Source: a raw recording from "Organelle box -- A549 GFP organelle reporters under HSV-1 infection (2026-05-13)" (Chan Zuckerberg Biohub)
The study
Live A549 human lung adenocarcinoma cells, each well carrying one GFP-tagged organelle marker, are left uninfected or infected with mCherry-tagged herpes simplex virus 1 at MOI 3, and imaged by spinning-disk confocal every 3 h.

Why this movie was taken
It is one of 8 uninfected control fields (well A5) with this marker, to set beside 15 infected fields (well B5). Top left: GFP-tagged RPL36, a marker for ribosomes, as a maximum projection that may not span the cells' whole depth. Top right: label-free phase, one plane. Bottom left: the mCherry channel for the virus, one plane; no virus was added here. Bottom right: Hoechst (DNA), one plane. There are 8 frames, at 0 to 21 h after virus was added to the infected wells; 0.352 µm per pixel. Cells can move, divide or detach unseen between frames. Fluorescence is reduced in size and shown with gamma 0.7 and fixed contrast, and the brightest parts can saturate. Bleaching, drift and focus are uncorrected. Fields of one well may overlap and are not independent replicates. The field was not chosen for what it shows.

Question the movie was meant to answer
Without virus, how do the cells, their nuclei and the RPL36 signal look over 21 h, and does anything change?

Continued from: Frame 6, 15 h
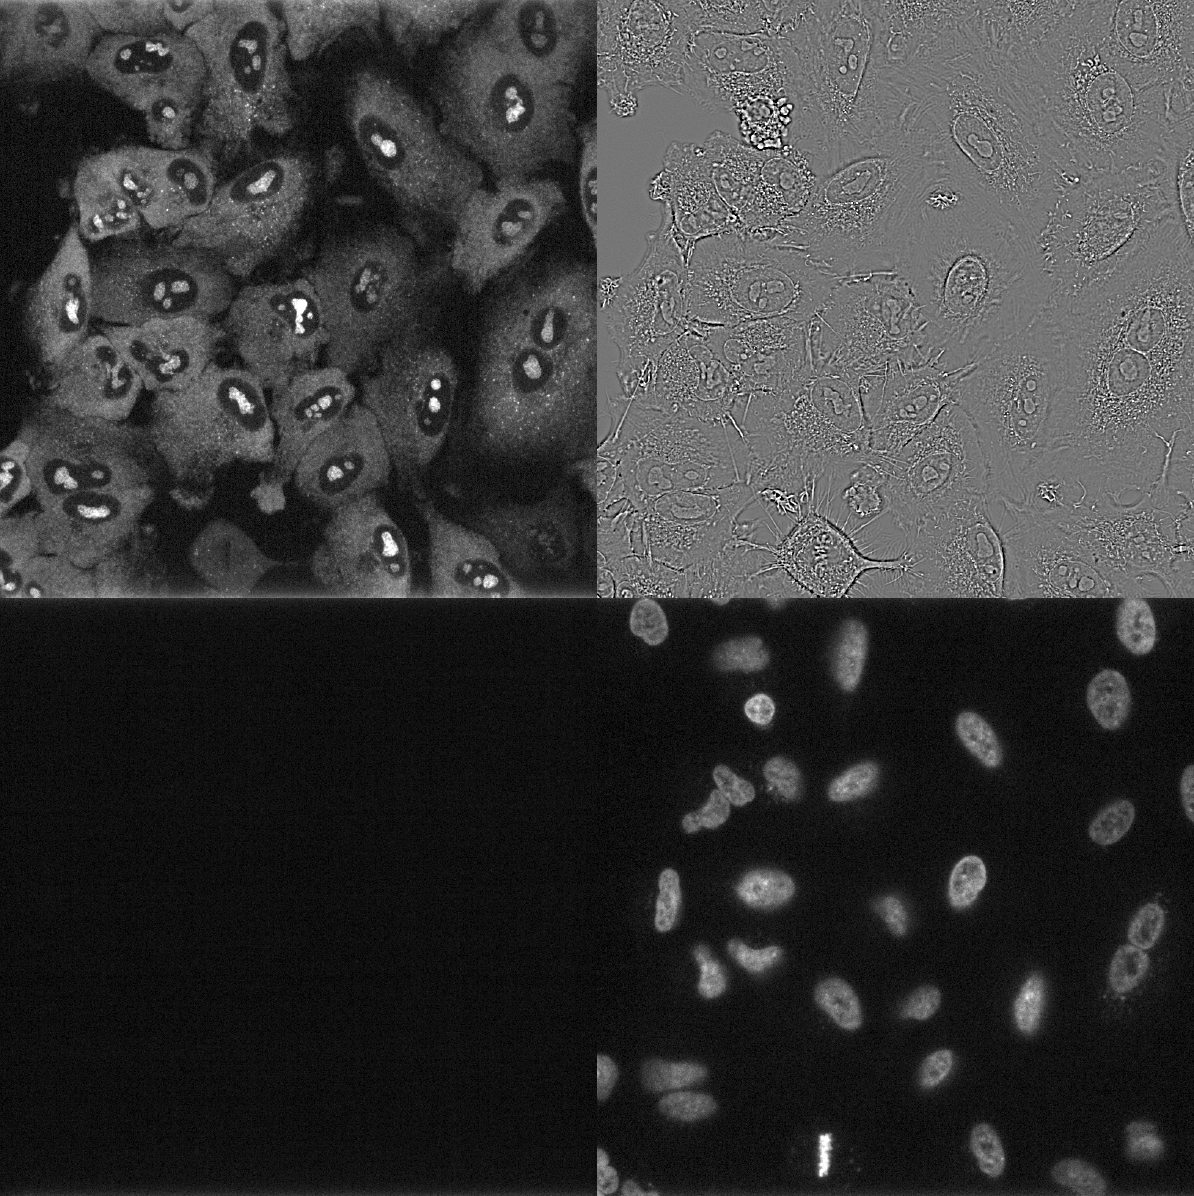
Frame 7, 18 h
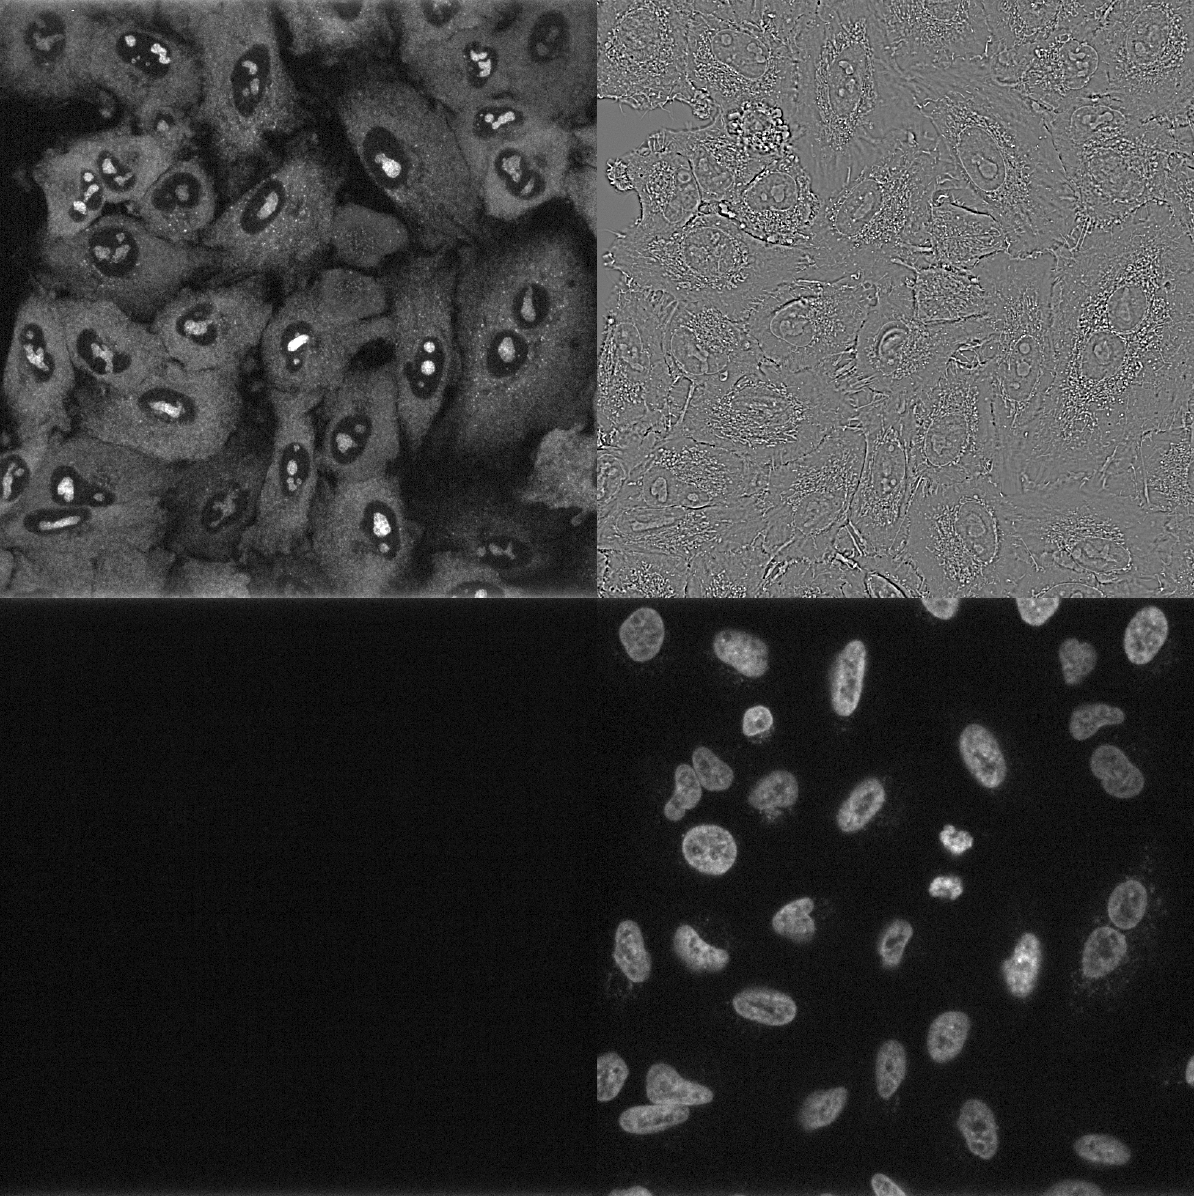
The sheet keeps dividing, and one division is caught at telophase or very early G1. The dim RPL36 cell whose compact, Hoechst-bright nucleus stood out at 15 h has probably become two neighbouring cells, each with a small, lobed, still-condensed nucleus. RPL36 is diffuse in both, without nucleoli or a clear dark nucleoplasm, so they have yet to rebuild the interphase pattern.

Near the upper right, one large nucleus has probably yielded two smaller, curved ones that already hold bright nucleoli, a later stage of the same recovery. The metaphase plate is gone; a nearby dim cell with irregular nucleoli is probably one daughter, but its sister is uncertain.

The touching lobed nuclei lie on either side of a sharp cell border in phase, although their RPL36-filled cytoplasm looks continuous, so they are probably two sister cells pressed together rather than one binucleate cell. The blebbing cell with the compact nucleus still blebs and keeps one small nucleolus, about a third dimmer at its peak than at 15 h. That small change could come from focus or from a real loss, and it does not show that the cell is dying. mCherry remains empty.

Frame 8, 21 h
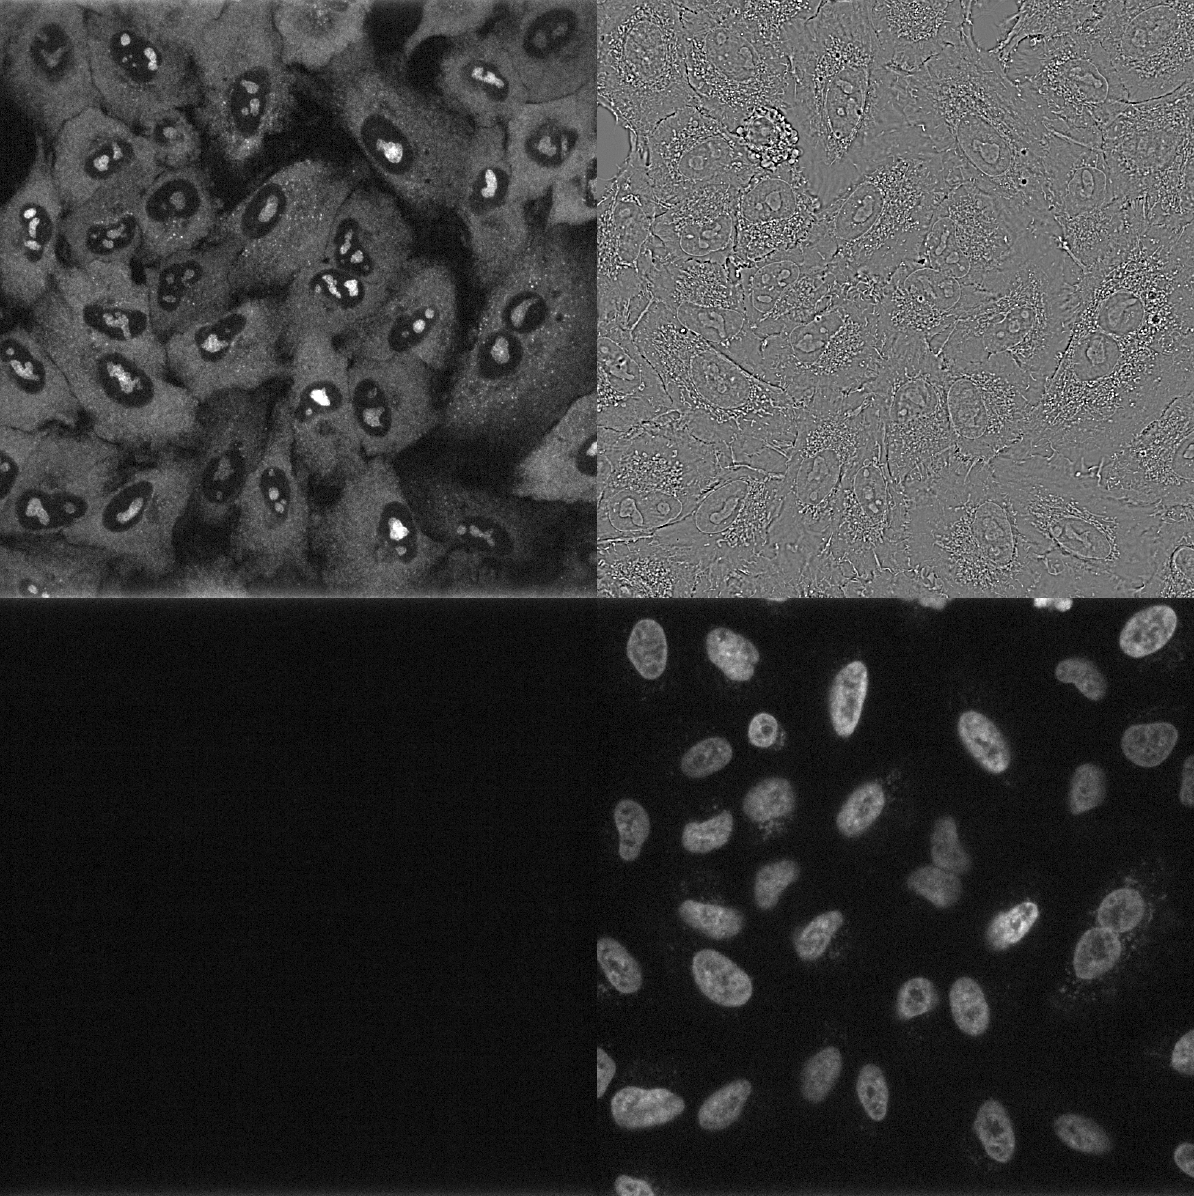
The sheet is still proliferating, and the telophase pair has completed the return to interphase. Its nuclei have enlarged, their chromatin has decondensed and dimmed, and both now hold several bright RPL36 nucleoli in dark nucleoplasm. Nearby, one large round nucleus has probably given way to two smaller ones with nucleoli already rebuilt. At the upper edge, an intensely Hoechst-bright DNA mass lies in a cell with diffuse RPL36, probably another mitosis, though it is cut off.

The touching lobed nuclei beside the gap now appear to lie apart in separate cells, as expected if cytokinesis had succeeded. The large cell at right does keep two adjoining nuclei in one cytoplasm, apparently binucleate. Faint Hoechst specks now lie around many nuclei, far more than at the start; dye held in lysosomes or cytoplasmic DNA could produce them.

The gap has nearly closed as cells spread into it. The blebbing cell persists, and its small nucleus still holds a nucleolus, so nothing yet shows it is dying. Over 21 h, this uninfected field shows migration, division and reversible nucleolar loss at mitosis, while interphase RPL36 organisation holds and mCherry stays empty.

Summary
A549 cells import RPL36, build it into pre-60S particles in nucleoli, and export these to the cytoplasm. The tag shows this as bright nucleoli in dark nucleoplasm, surrounded by diffuse cytoplasm, and interphase cells kept that pattern from 0 to 21 h. The sheet crawled, spread and proliferated: cell-free space fell from about 38% to 5% of the field, and nuclei in view rose from roughly 27 to nearly 40, partly through migration.

Dividing cells lost nucleolar RPL36 and regained it: mitotic cells at 6, 9 and 15 h had condensed chromosomes and diffuse RPL36, probable daughters at 12 h held several foci, and a telophase pair at 18 h had rebuilt nucleoli by 21 h. Disassembly at mitosis, known from other cells [PMC7397901], and reassembly as rDNA transcription resumes explain this.

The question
Yes, things change without virus, but in the ways expected of a growing culture. Cells become denser, move and divide. Most nuclei stay smooth and oval, while new daughters are smaller, often lobed or curved, and briefly Hoechst-bright. Interphase RPL36 stays nucleolar and cytoplasmic throughout: median cytoplasmic signal is about the same at 0 and 21 h, and nucleoli stay roughly two to three times brighter than cytoplasm. A few cells bleb or carry DNA fragments, and mCherry stays at background, whereas in an infected field it rises clearly from 12 h. The movie answers clearly for the qualitative pattern in this field, but only partly for rates, lineages or RPL36 amount: sampling is every 3 h, bleaching and focus are uncorrected, and this is one field of one well.

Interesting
First, two probable sisters from the division seen at 6 h diverge. Both blebbed with DNA specks nearby. One blebbed heavily at 12 h but had probably spread by 15 h; the other was largely flat at 12 h, then blebbed again around a small nucleus from 15 to 21 h. Unequal chromosome segregation could explain this. Blebbing here is reversible and is no sign of death by itself. Confidence is low to moderate, because identities cross 3 h gaps. Imaging every 5 min with H2B and a caspase reporter would test it.

Second, the lumpy nucleus and the binucleate cell at right show no division, although the sheet around them divides. The lumpy nucleus even looks healthier with time: its Hoechst signal dims and its RPL36 nucleoli brighten about threefold from 0 to 15 h, though flattening or focus could contribute. These cells may be arrested, tetraploid or senescent, or simply slow cycling. Persistence is fairly secure; arrest is a guess. FUCCI, p21 staining and DNA content would distinguish these.

Third, faint Hoechst specks surround the binucleate cell's nuclei from 6 h and many nuclei by 21 h, rising from about 0.4 to 3.4 per nucleus in view. Two other uninfected fields of this well show the same rise, so it is not peculiar to this field, although better focus after 3 h may exaggerate it. The specks could be dye in lysosomes, mitochondrial DNA, cytosolic chromatin or mycoplasma; their cause is unknown. LysoTracker, TFAM and cGAS labelling, a mycoplasma PCR and a dye-free control would help.

